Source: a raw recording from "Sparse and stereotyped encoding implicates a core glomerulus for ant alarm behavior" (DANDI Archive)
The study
The authors image odour-evoked calcium responses in the antennal lobe, the brain's first smell centre, of living clonal raider ants (Ooceraea biroi). They ask how alarm pheromones are represented across its glomeruli and how alike this is between individuals.

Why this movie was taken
It is one of many recordings, in the unilateral alarm pheromone set, made to compare pheromones, general odorants and a paraffin oil control across ants. It was not chosen for what it shows and may be uneventful. A worker 92-99 days into adulthood, expressing GCaMP6s in olfactory sensory neurons (ObirOrco-QF2, 15xQUAS-GCaMP6s, ie1-DsRed), received 48% 4-methyl-3-heptanone from 2.3 to 7.3 s. Right antennal lobe; up is lateral, right anterior, though the picture may be rotated or mirrored. Left: fluorescence, brighter when calcium rises in the axons. Right: rise over the first two volumes, black 0% or less to white +181%; falls are not shown. Two-photon maximum projection of 8 of 33 planes (35-140 µm deep), so depth is lost; 40 volumes, about 1.2 s apart, 0 to 47.18 s; 0.385 µm per pixel. Sideways movement was corrected; bleaching was not. Movement or depth drift can cause speckle, patches or bright edges on the right.

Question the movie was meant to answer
Does calcium in the antennal lobe change around the odour pulse and, if so, where, when and for how long?

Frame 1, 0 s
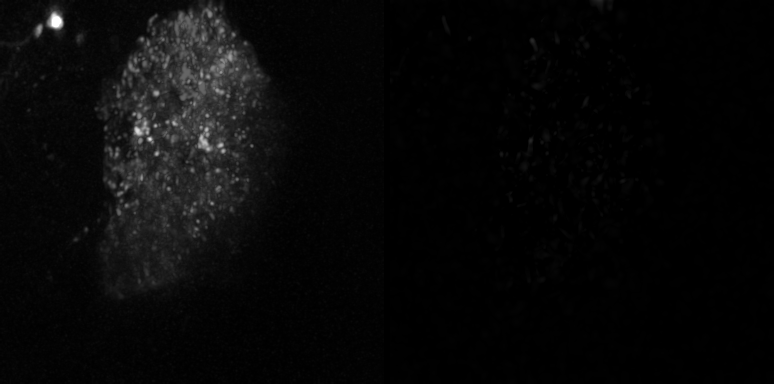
The antennal lobe is resting before the odour arrives, its sensory axons holding a baseline level of calcium. Olfactory sensory neurons have their cell bodies in the antenna and send axons through the antennal nerve into the lobe. There, axons whose cells share a receptor generally converge on one glomerulus; clonal raider ants have roughly 500 glomeruli. GCaMP6s sits in these Orco-expressing inputs, so it reports calcium entering their axons and terminals when spikes arrive. The projection neurons and local interneurons that read and modify this input are not labelled.

The resting indicator already outlines the neuropil as a dense field of bright puncta, probably axon swellings and terminals, with a dimmer, smoother region toward one end. Bright puncta may simply contain more indicator, so they need not be more active. A very bright body with a fine process lies outside the lobe; its identity is unclear, but it is unlikely to be a sensory neuron soma.

The rise map is almost black, as it must be when this volume helps define the baseline; its faint flecks are best read as small movements or noise. The pulse of 4-methyl-3-heptanone, an alarm pheromone, will test whether a few glomeruli respond or many, and for how long.

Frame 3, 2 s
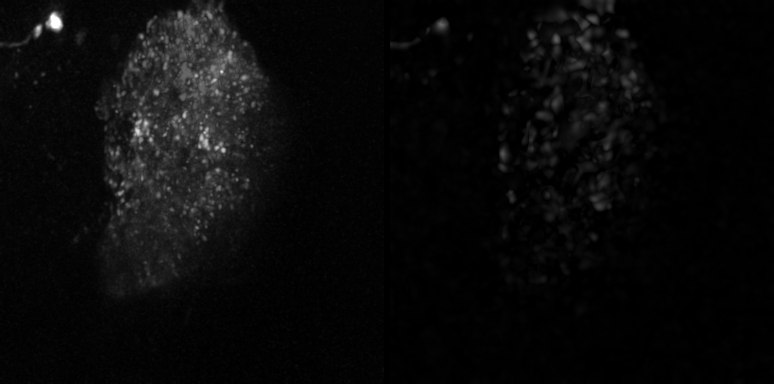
The brain has most likely shifted slightly in depth just as the pheromone pulse begins, so this is not yet a convincing odour response. Weak rises are scattered over most of the lobe as small patches and streaks next to unchanged tissue. Their sudden appearance in the third volume is partly built in, because the first two volumes set the baseline and cannot show a rise; the fluorescence pattern already differed almost as much between those two. The bright body outside the lobe rises too, and its thin process comes into clearer view, as expected if a different depth of tissue moved into the imaged planes. Some of the lobe's axon puncta also change in sharpness and brightness.

The cause may be muscle contraction or haemolymph pumping in the living ant; a startle to the pulse is possible, but the frames cannot show it. Early calcium entry in some sensory axons could be hidden in the speckle, because the pulse starts at about 2.3 s. Real glomerular input should fill compact, rounded territories and strengthen over the next volumes, and none stands out yet.

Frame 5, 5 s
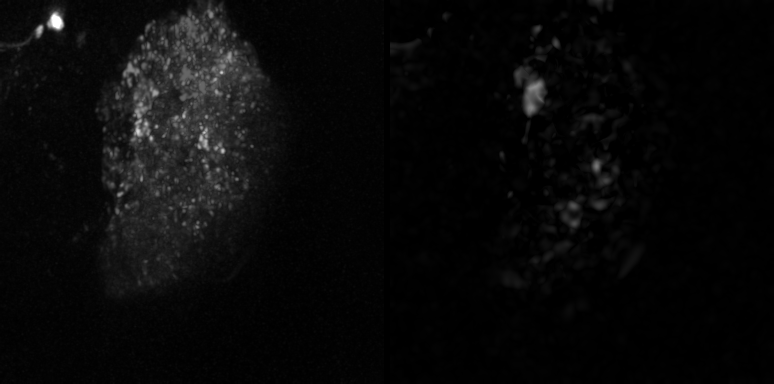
Sensory axons in one small part of the lobe now appear to be responding to the pheromone, and a second site is probably starting. Calcium rises abruptly between about 4 and 5 s in a compact territory near the lobe margin facing the bright outside body, with a weaker patch beside it. The axon puncta there brighten well over half above rest in the fluorescence. This is what one or two glomeruli should look like when neurons sharing a receptor fire together and calcium enters their terminals.

Farther from that margin, a weak, broken ring with one brighter corner and a smaller faint ring also emerge from the speckle. Their compact outlines suggest weak or just-beginning glomerular input, though they are much fainter than the first territory.

Depth drift is a weaker explanation for the first territory, because the scattered rises fade and the outside body's rise is already almost gone when it lights up. That also supports the earlier reading of the 2 s speckle as movement. The delay after 2.3 s probably combines odour travel, receptor activation and the indicator's own lag.

A thin streak below the territory could be incoming axons or a shifted edge. So far, most of the lobe shows no clear rise, so the input looks sparse.

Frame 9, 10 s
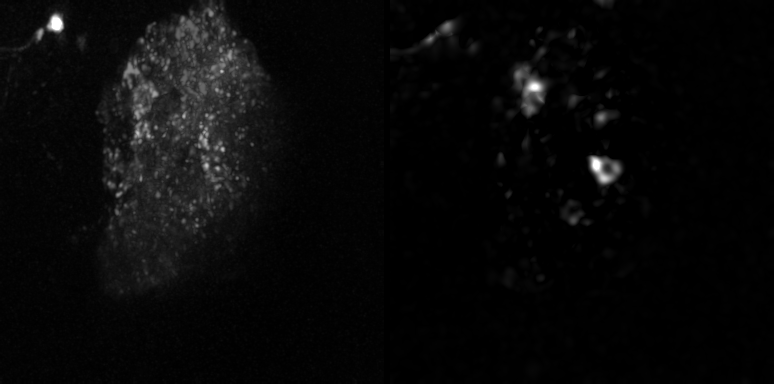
Sensory axons of a second glomerulus have joined the response strongly, and the input is outlasting the odour. Deeper in the lobe (farther from that margin; true depth is lost), the faint ring of 5 s grows about threefold by 6 s to a rise of about 50%. It strengthens further, to about 65% at 10 s, nearly 3 s after the pulse ended. It measures about 13 by 10 µm. The first territory also persists, near 60%, with its weaker neighbour. The smaller ring was strongest at 5 to 6 s and has already weakened, so any input there is weak and brief.

The hollow shape need not mean that the centre is silent. The centre holds a bright punctum that was there before the odour, which by itself lowers its relative rise, and it also brightens, by about half as much as the ring in relative terms. Terminals concentrated in the outer shell, as in some honeybee receptor neurons (PMC4148592), remain possible.

Persistence probably combines lingering odour, continued firing and slow GCaMP6s decay; the frames cannot separate them. The outside body and process rise again from 7 s, so slight drift has returned and could contribute to the first territory's bright tip at 10 s. The stable main ring is harder to explain that way. Most of the lobe still shows no clear rise.

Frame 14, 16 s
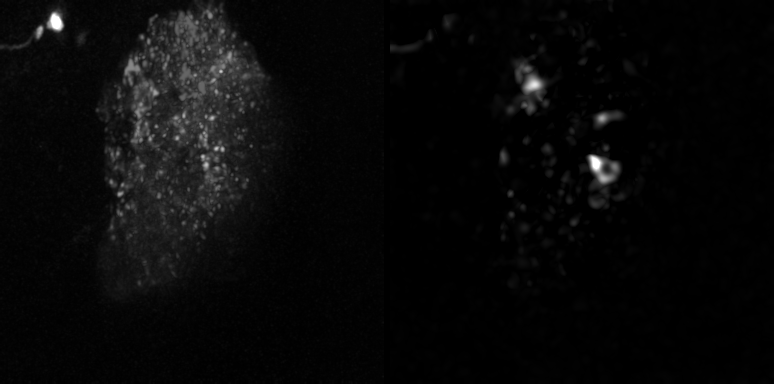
Sensory axons in the two strongest territories keep their calcium high almost 9 s after the odour valve closed. The deeper ring peaks near 11 s, so its calcium kept climbing after the valve closed, then dims only slightly by 16 s. The first territory and its neighbour hold their places, but at 16 s its broad part dims while a bright spot at its top edge stays. GCaMP6s usually decays within a few seconds, so indicator lag alone now looks like a poor explanation. More likely, 4-methyl-3-heptanone lingers at the antenna or its receptors keep the neurons firing, though slow calcium clearance could add to this.

A small patch between these territories has strengthened since 8 s and persists, becoming a little broader; it may be another weakly driven glomerulus or tissue moving into view.

The brain is still moving: streaks cross the lobe at 13 s and vanish by 15 s, while the outside process brightens and fades. The main ring does not follow these swings, which supports real input. The smaller ring, weakening since 6 s, is nearly gone after 13 s as a faint patch appears beside the main ring; weak input ending or a depth shift could explain this.

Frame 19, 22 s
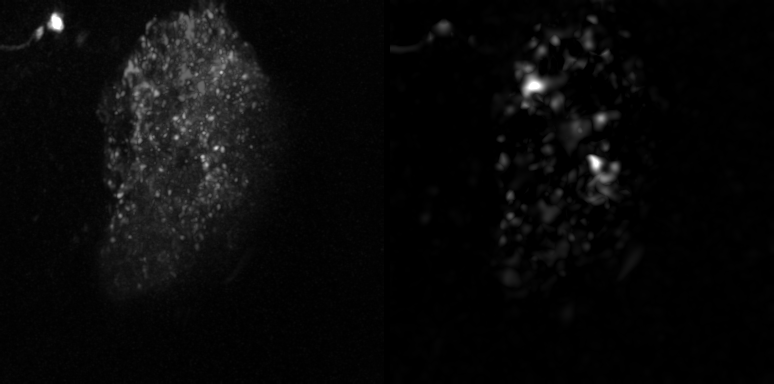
Sensory axons of both main territories are beginning to lose calcium, about 11 to 15 s after the pheromone ended. The deeper ring holds until 18 s, then dims and becomes broken by 22 s, with one corner still bright. The ring is already weaker at 19 s, when the speckle is low, so a real decline is likely: pheromone probably clears from the antenna, firing falls and calcium is pumped out. The lobe as a whole has dimmed by only a few per cent since 10 s, too little for bleaching to explain the loss; drift out of the imaged planes could add to it.

The first territory also declines, its broad part losing roughly a third of its 10 s rise by 22 s. Only the bright spot at its top edge strengthens, at 21 to 22 s, together with renewed speckle across the lobe, so movement probably feeds that spot.

A smooth, faint patch between the two appears at 17 to 18 s, nearly vanishes at 19 s and returns with the speckle; it was also faintly present at 4 and 6 s. This on-off pattern fits tissue moving through the imaged depth better than a newly recruited glomerulus. The small patch beside it persists, still compatible with weak input.

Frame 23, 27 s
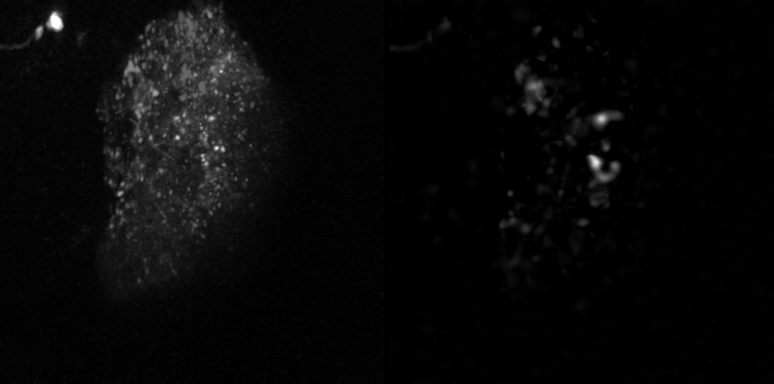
Sensory axons of both main territories still hold raised calcium almost 20 s after the pheromone ended, at about half their 10 s level. The deeper glomerulus keeps dimming at much the same pace, its ring reduced to a bright corner and a curved arc that outlast changes in the speckle.

The territory near the lobe margin has two parts that behave differently. The bright spot at its top edge stays strong until 25 s, though fluctuating, then drops within one volume just as speckle fades across the lobe; a fall this sudden and shared fits a depth shift. The broader territory hardly changes in that step and stands out at 27 s as a dim, patchy remnant with a rise of about 30%. Its slow loss, alongside the ring's, is what falling sensory input and calcium clearance should produce.

The small patch between them strengthens by 23 s and stays at 27 s when the speckle is low, which makes weak, lasting input to another glomerulus more credible. Its late gain, with no new odour, is probably tissue moving into better view. The smooth patch beside it still fluctuates, as movement would predict.

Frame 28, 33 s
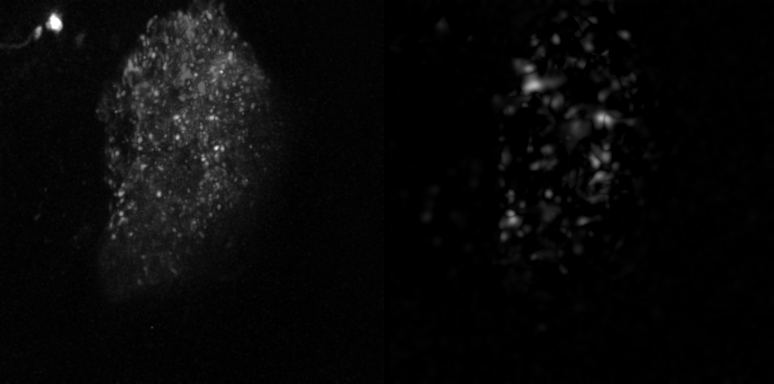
The brain has most likely slipped back to the displaced depth it held before 27 s, so small changes in individual glomeruli are hard to read. Between 27 and 28 s the bright spot at the top edge of the marginal territory returns within one volume, just as speckle spreads across the lobe again to about its 21 to 25 s level, and both last until 33 s. Renewed firing there, 20 s after the odour, is possible but less likely.

Beneath that spot, the marginal territory goes on dimming, to roughly a quarter of its 10 s rise by 33 s. The deeper glomerulus probably continues to lose calcium too. Its arc breaks up abruptly at 28 s, as a shift would cause, but its bright corner fades more gradually and by 33 s barely exceeds the speckle. Falling sensory input and calcium clearance would fit this shared slow phase, with drift contributing and bleaching adding little.

The small patch between them persists, peaking around 29 to 30 s, then dimming and splitting. Weak lasting input remains possible, but its changing shape again suggests movement.

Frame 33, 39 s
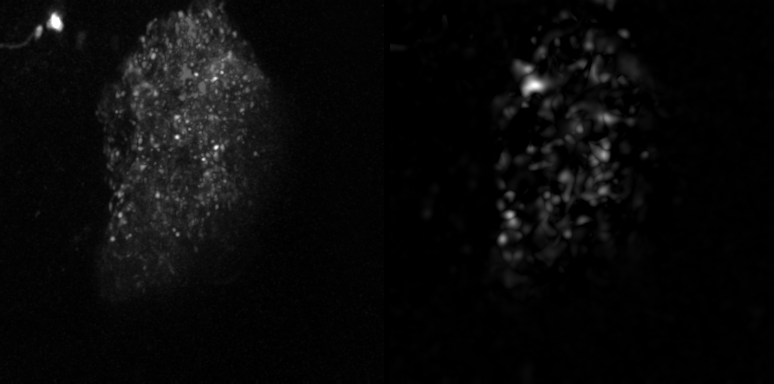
The brain is still moving in depth, and this dominates the signal; no new sensory response is evident about 30 s after the pheromone. The marginal territory loses its bright spot between 34 and 35 s, stays dim at 36 s, then regains it by 38 s. Axon calcium is unlikely to fall and return so abruptly without a new stimulus. The outside body and process do the reverse, rising at 35 to 36 s and fading by 39 s, as expected if different depths move into view.

The quiet volumes at 35 to 36 s give the clearest late look at the response. With the spot gone, the marginal territory shows only a dim rise of about 20%, so most of its calcium has probably cleared. The deeper glomerulus's corner and the small patch between the territories still stand out, so their sensory axons may retain some calcium, though displaced puncta could look similar. By 38 to 39 s the patch dims and streaks cover the former ring. Broader speckle across the lobe makes movement the likelier cause than clearance, so the response's end cannot be timed here.

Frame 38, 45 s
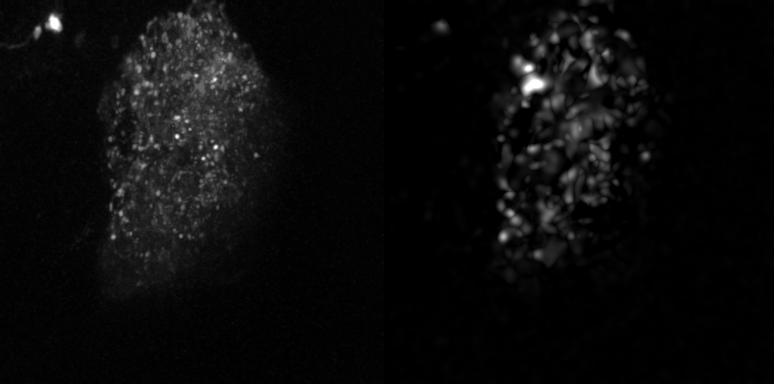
The antennal lobe shows no new sensory response nearly 38 s after the pheromone, and the brain is drifting farther from its starting position. A mosaic of small rises covers the lobe and keeps broadly the same layout from 40 to 45 s while growing stronger, as the axon puncta match their resting pattern less and less. Sensory axons recruited by an odour should brighten in compact territories, so tissue offset from its starting depth is the better explanation.

The spot at the top edge of the marginal territory stays the strongest rise, dipping at 41 s and recovering, while its neighbour brightens by 45 s. Lasting calcium there is possible, but this spot has repeatedly come and gone with the speckle, so displaced puncta probably supply much of the signal. The outside body now rises alongside it from 40 s, unlike at 35 to 39 s, so the two have no fixed relation.

The deeper glomerulus no longer stands out as a ring. Its input has probably waned, but the surrounding speckle could equally hide a remnant.

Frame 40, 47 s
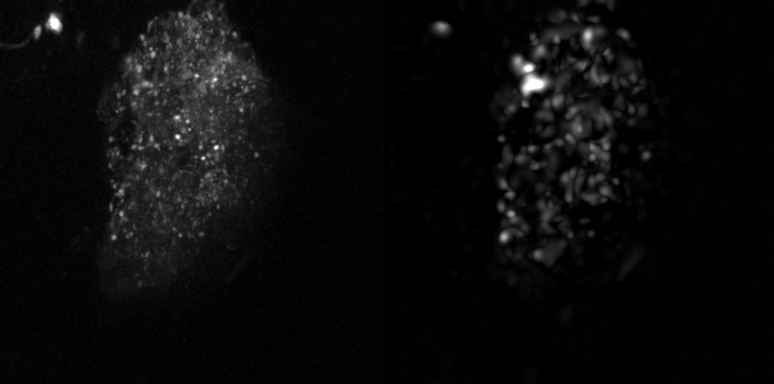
The antennal lobe ends the recording with no new sensory response, almost 40 s after the pheromone stopped. The mosaic of small rises keeps largely the same layout and dims slightly by 47 s, so tissue offset from its starting depth still explains it better than widespread axon firing. The brain is still moving: the outside body's rise strengthens, and a faint elongated structure beyond the lobe's far edge brightens again, as it did at 4 to 5, 21 to 22 and 40 s, probably passing in and out of the imaged planes.

The spot at the top edge of the marginal territory remains the strongest rise, while its neighbour dips at 46 s and recovers by 47 s, a swing too brief to read as a change in input. Residual calcium there is possible but cannot be separated from displaced puncta.

Overall, the best evidence for odour input is the sparse, localised rise soon after pheromone onset, in the deeper ring and the broad marginal territory. Both persisted past the pulse, began fading around 18 to 22 s and were near half strength by 27 s. When calcium fully returned to rest remains unresolved.

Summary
Olfactory sensory neurons in the antenna send axons into the antennal lobe, where axons sharing a receptor generally converge on one glomerulus. GCaMP6s in these axons reports calcium entering when spikes arrive. At 0 s the lobe rested, its punctate fluorescence setting the baseline. Scattered rises at about 2 s most likely came from a depth shift. After 4-methyl-3-heptanone began at 2.3 s, axons in a compact territory near the lobe margin rose strongly between about 4 and 5 s; those in a ring deeper in the lobe began weakly by 5 s and rose strongly by 6 s. A smaller ring rose briefly and a small patch slowly, both uncertain as input; most of the lobe showed no clear rise. Both main territories stayed raised to 16 s, well past the pulse's end at 7.3 s, then faded together from about 18 s to roughly half strength by 27 s. Depth movement intruded throughout, making one spot at the territory's edge come and go, and from about 37 s a growing mosaic of small rises covered the lobe without any clear new response.

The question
The movie answers this partly. Calcium very probably rises around the pulse, in at least two compact territories: one near the lobe margin and one deeper, both from about 5 s, the second growing later. The 10 s frame shows this best, because both stand out while most of the lobe stays dark. In a second recording from the same ant with the same pheromone, both rise at the same places and times, which movement would hardly reproduce. The response outlasts the odour: both territories are strong beyond 10 s and near half strength by 27 s, whereas the lobe as a whole dims too little for bleaching to explain it. At 35 s the marginal territory keeps a rise of about 20%, but the end cannot be timed, because speckle at 39 and 47 s hides any remnant. The late bright spot at its edge is unreliable. Falls are not displayed, only 8 of 33 planes are shown, and without this ant's paraffin oil control pheromone specificity cannot be established. In the same ant's recording with 6-methyl-5-hepten-2-one, the ring stayed silent, but the marginal spot and small patch rose amid speckle.

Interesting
1. The deeper glomerulus responds as a ring with a dark core (10 s). The ring recurs in the second recording, but a bright resting punctum sits in its centre here and lowers the relative rise there, and the centre does brighten. Terminals may still concentrate in its outer shell, as in some honeybee receptor neurons (PMC4148592), but confidence is low. Examine single planes, then stain receptor axons and projection neuron dendrites.

2. Sensory input to that ring climbs until about 11 s and stays high about 10 s after the pulse. Lasting receptor activation could prolong an alarm signal, and fly sensory axons can also show calcium changes after an odour ends (PMC5960692), but lingering odour or slow calcium clearance would look similar. I am fairly confident of the persistence, not its cause. Measure odour at the antenna with a photoionisation detector, record sensory spikes and vary concentration.

3. The marginal territory is already strong at 5 s, when the ring has reached only about a quarter of its later rise. The second recording shows the same lead, so I am fairly confident of it. Different receptor sensitivity or firing onset could explain it, though planes are scanned sequentially and volumes take 1.2 s. Repeat trials with fast single-plane imaging and several doses.

